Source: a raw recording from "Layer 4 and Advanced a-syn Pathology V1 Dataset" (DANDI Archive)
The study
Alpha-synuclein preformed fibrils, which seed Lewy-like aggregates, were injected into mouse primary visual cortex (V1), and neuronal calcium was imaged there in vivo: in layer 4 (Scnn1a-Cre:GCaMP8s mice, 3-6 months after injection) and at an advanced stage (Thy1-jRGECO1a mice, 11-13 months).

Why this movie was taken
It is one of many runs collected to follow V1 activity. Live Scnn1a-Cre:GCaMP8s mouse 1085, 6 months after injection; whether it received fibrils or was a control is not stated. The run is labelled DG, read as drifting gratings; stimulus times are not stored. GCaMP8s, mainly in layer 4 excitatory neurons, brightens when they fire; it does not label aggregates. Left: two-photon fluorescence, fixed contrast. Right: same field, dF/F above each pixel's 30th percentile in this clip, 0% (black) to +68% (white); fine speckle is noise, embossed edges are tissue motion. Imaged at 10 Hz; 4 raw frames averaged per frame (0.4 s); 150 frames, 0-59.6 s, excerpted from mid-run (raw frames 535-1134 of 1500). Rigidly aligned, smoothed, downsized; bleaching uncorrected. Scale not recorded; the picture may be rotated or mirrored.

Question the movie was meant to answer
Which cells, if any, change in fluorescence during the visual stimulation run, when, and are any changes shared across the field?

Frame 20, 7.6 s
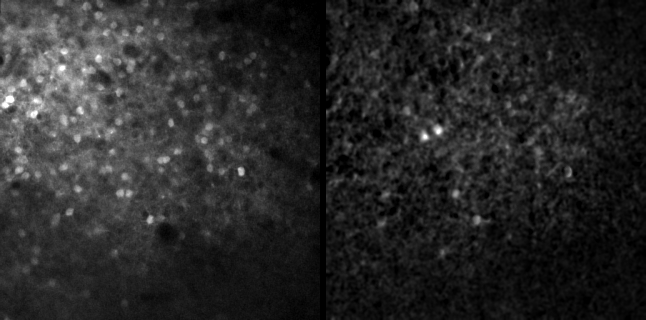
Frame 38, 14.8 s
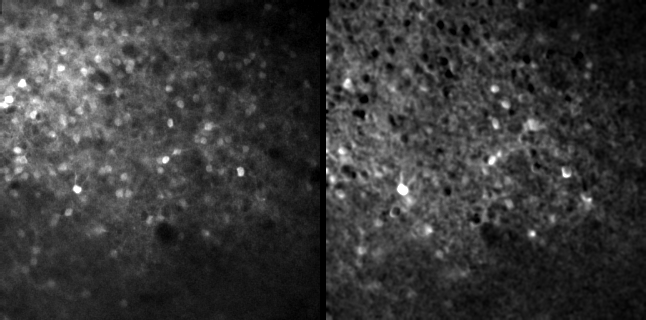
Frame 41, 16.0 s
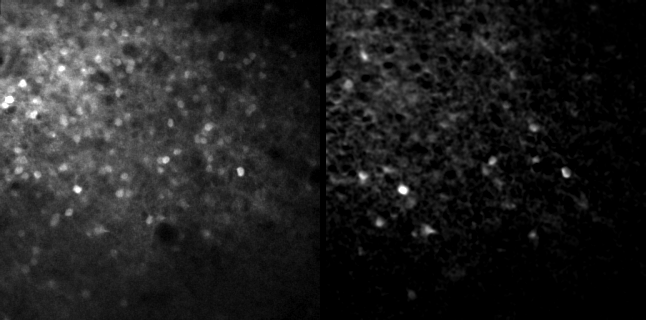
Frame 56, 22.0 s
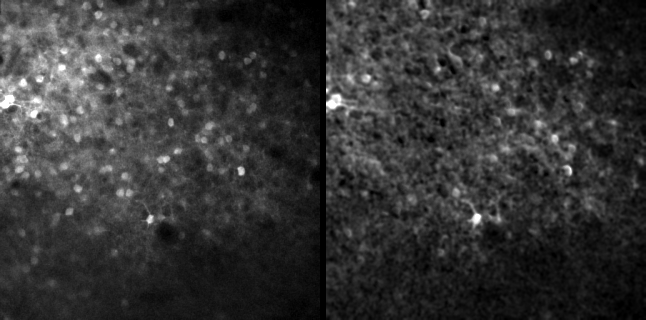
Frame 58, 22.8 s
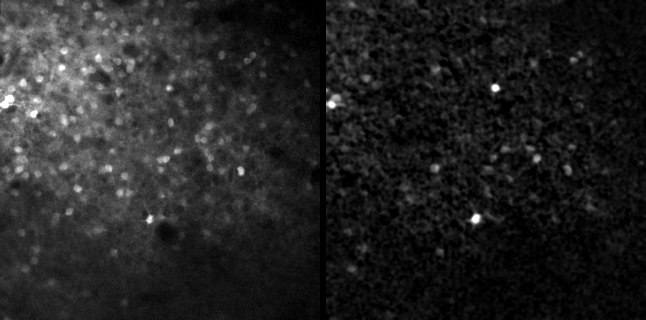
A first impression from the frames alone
Shared rises recur about every 4 s and appear paced by repeated stimulation. Broad rises in the diffuse signal come and go roughly every 4 s through the clip. My earlier analysis gave a 3.97 s rhythm that tissue movement does not follow. It recurs at nearly the same period and phase in two other grating runs of this mouse, and was not significant in a spontaneous run or in grating runs of two other mice. A repeating grating is the likeliest pacemaker. It is puzzling that two other mice lack it under what should be similar stimulation. Different stimulus timing, weaker responses, or an animal-specific rhythm could explain that.

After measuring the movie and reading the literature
Four-second brain rhythm probably follows the visual stimulus
Brain tissue in this mouse brightens together about every four seconds, and cells keep a similar beat in four of five visual-stimulation recordings (two of three mice) however they are analysed, which probably reflects a regularly repeating picture on the screen, although no stimulus times were stored and the single control recording is not entirely free of the beat.

Primary visual cortex answers gratings with activity in many neurons and a broader glow from the dendrites and axons between them. Is a glow returning every 4 s such an answer, and do two other mice lack it? The decisive test, alignment to stimulus times, cannot be run because none are stored.

The rise is real in 3 of 3 runs of mouse 1085. In the main clip the whole field swings by 5.0% against 1.2% at neighbouring frequencies. Periods are 3.97, 3.96 and 3.96 s, with errors near 0.02 s, across three months. Phase holds through the minute, and removing sideways movement leaves the rhythm. Cycles are uneven: it explains 29% of variance. The phase match between runs is loose enough to occur by chance. The vessel follows with about a quarter of the surrounding swing, as out-of-focus tissue light would; an additive screen leak would be equal in both.

The other mice need correcting. In 1152 cells carry the line under 5 of 5 background corrections (p 0.005-0.010). In 1004 the whole field lacks it and cells show it under only 2 of 5 (p 0.020 and 0.030; otherwise 0.075-0.249). So the cell rhythm is secure in 4 of 5 grating runs and 2 of 3 mice.

The control is weaker than first stated. The single spontaneous run, from a fourth mouse, has a small line with p=0.045-0.08, and 0.25 Hz ranks first under 3 of 5 corrections. Its cells do not hold phase across thirds of the clip at 0.252 Hz (-0.004, against 0.146-0.238 in all five grating runs). Cell-derived periods also vary, 4.00-4.07 s.

The best explanation remains a stimulus repeated about every 4 s, about 75% likely. Seen: a narrow, phase-stable line with a repeatable period in one mouse and a similar cell line in a second. Untested: the clock, and why the diffuse signal varies. An endogenous rhythm near this frequency is the main rival. Depth movement was not measured, and image texture keeps some of the rhythm after brightness is removed. Averaging four raw frames could fold in faster motion near 2.25 or 2.75 Hz, but at a gain of about 0.1, so it is unlikely to explain 5%. One-minute excerpts limit every frequency estimate.

No source paper was found. The nearest opened work shows coherent neuropil responses to gratings in mouse V1 (PMC5519560); layer 4 neuropil and cells also respond (PMC6971207; PMC7092962). Injection status is unknown, so nothing here concerns synuclein. What is left is a probable 4 s cycle for these files: ordinary biology.

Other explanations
Endogenous rhythm near 0.25 Hz (arousal, respiration-linked or slow population activity): about 12%. For: borderline spontaneous line, unequal cell periods. Against: minute-long stable phase and a period equal to within 0.2% (errors about 0.5%) across three runs of 1085.
Monitor light leak as main cause: about 5%. Against: amplitude grows from 4.2 to 20.8 raw units with local brightness, vessel 4.0 v surround 15.4; cells keep the line after background removal. A small leak (up to about 2.4 units) is possible.
Depth movement or breathing: about 4%. Depth motion was not measured. Image texture with brightness regressed out still carries 0.252 Hz in main, 16238785 and 1004 (2.63, 2.07, 1.75 times neighbours), which counts for it, although cell activity also adds texture. Cells of differing phase argue against it.
Laser, aliasing or compression: about 4%. Averaging four frames lets 2.25 or 2.75 Hz fold to 0.25 Hz at gain 0.10-0.12, so a 5% line would need a raw swing of roughly 45%: unlikely. A laser change would be proportional; relative amplitude runs 3.7-7.4%.
Fibril pathology: untestable; injection status not stored.

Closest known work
Nearest: PMC5519560 (opened): drifting gratings in mouse V1 layer 2/3 drive neuropil responses stronger and more reliable than neighbouring somata, coherent over 200 um. Same: shared diffuse rises during gratings. Differs: layer 2/3, OGB/GCaMP6s, known times (0.5-0.6 s on, 1.5 s off). 
PMC6971207 (opened): Scnn1a-Cre layer 4 GCaMP6f, one-photon endoscopy; somatic and neuropil grating responses change differently with familiarity. Same line and layer; phase-reversing stimulus, no fibrils.
PMC7092962 (opened): about 90% of layer 4 neurons respond to gratings; vessel fluorescence used to estimate out-of-focus contamination (0.35-0.72). Same: a vessel that follows tissue. Differs: known timing, no fibrils.
PMC8643497 (opened): fibril-seeded mice, somatosensory layer 2/3, more whisking-linked synchrony; different area and injection site.
Left as new: only the inferred 4 s cycle for these files; no new biology.

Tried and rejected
Direction-sequence repeats between cycles: only slow drift. Common start time: three-run phase agreement 0.87-0.92 for 3.97-4.03 s, too few runs. Non-cell patches also carry the line (0.97-1.55 in grating runs, 0.96 spontaneous), so it is not soma-specific. Frequency scan: 0.25 Hz is the only frequency with p<=0.025 in 1152 and, after regression, in 1004; other frequencies passing elsewhere are mainly 0.5 Hz, but isolated ones (0.46, 0.68, 0.72, 0.80, 1.02, 1.04 Hz) show the rate of chance hits. Sensitivity: injected 4.5% whole-field rhythm found in 79-100% of trials; 0.2 SD added to 30% of spontaneous cells raised prominence from 1.23 to 1.47. First movement script failed and was rerun. My first draft called the line present in all three mice and the control silent; a check did not support that strength.

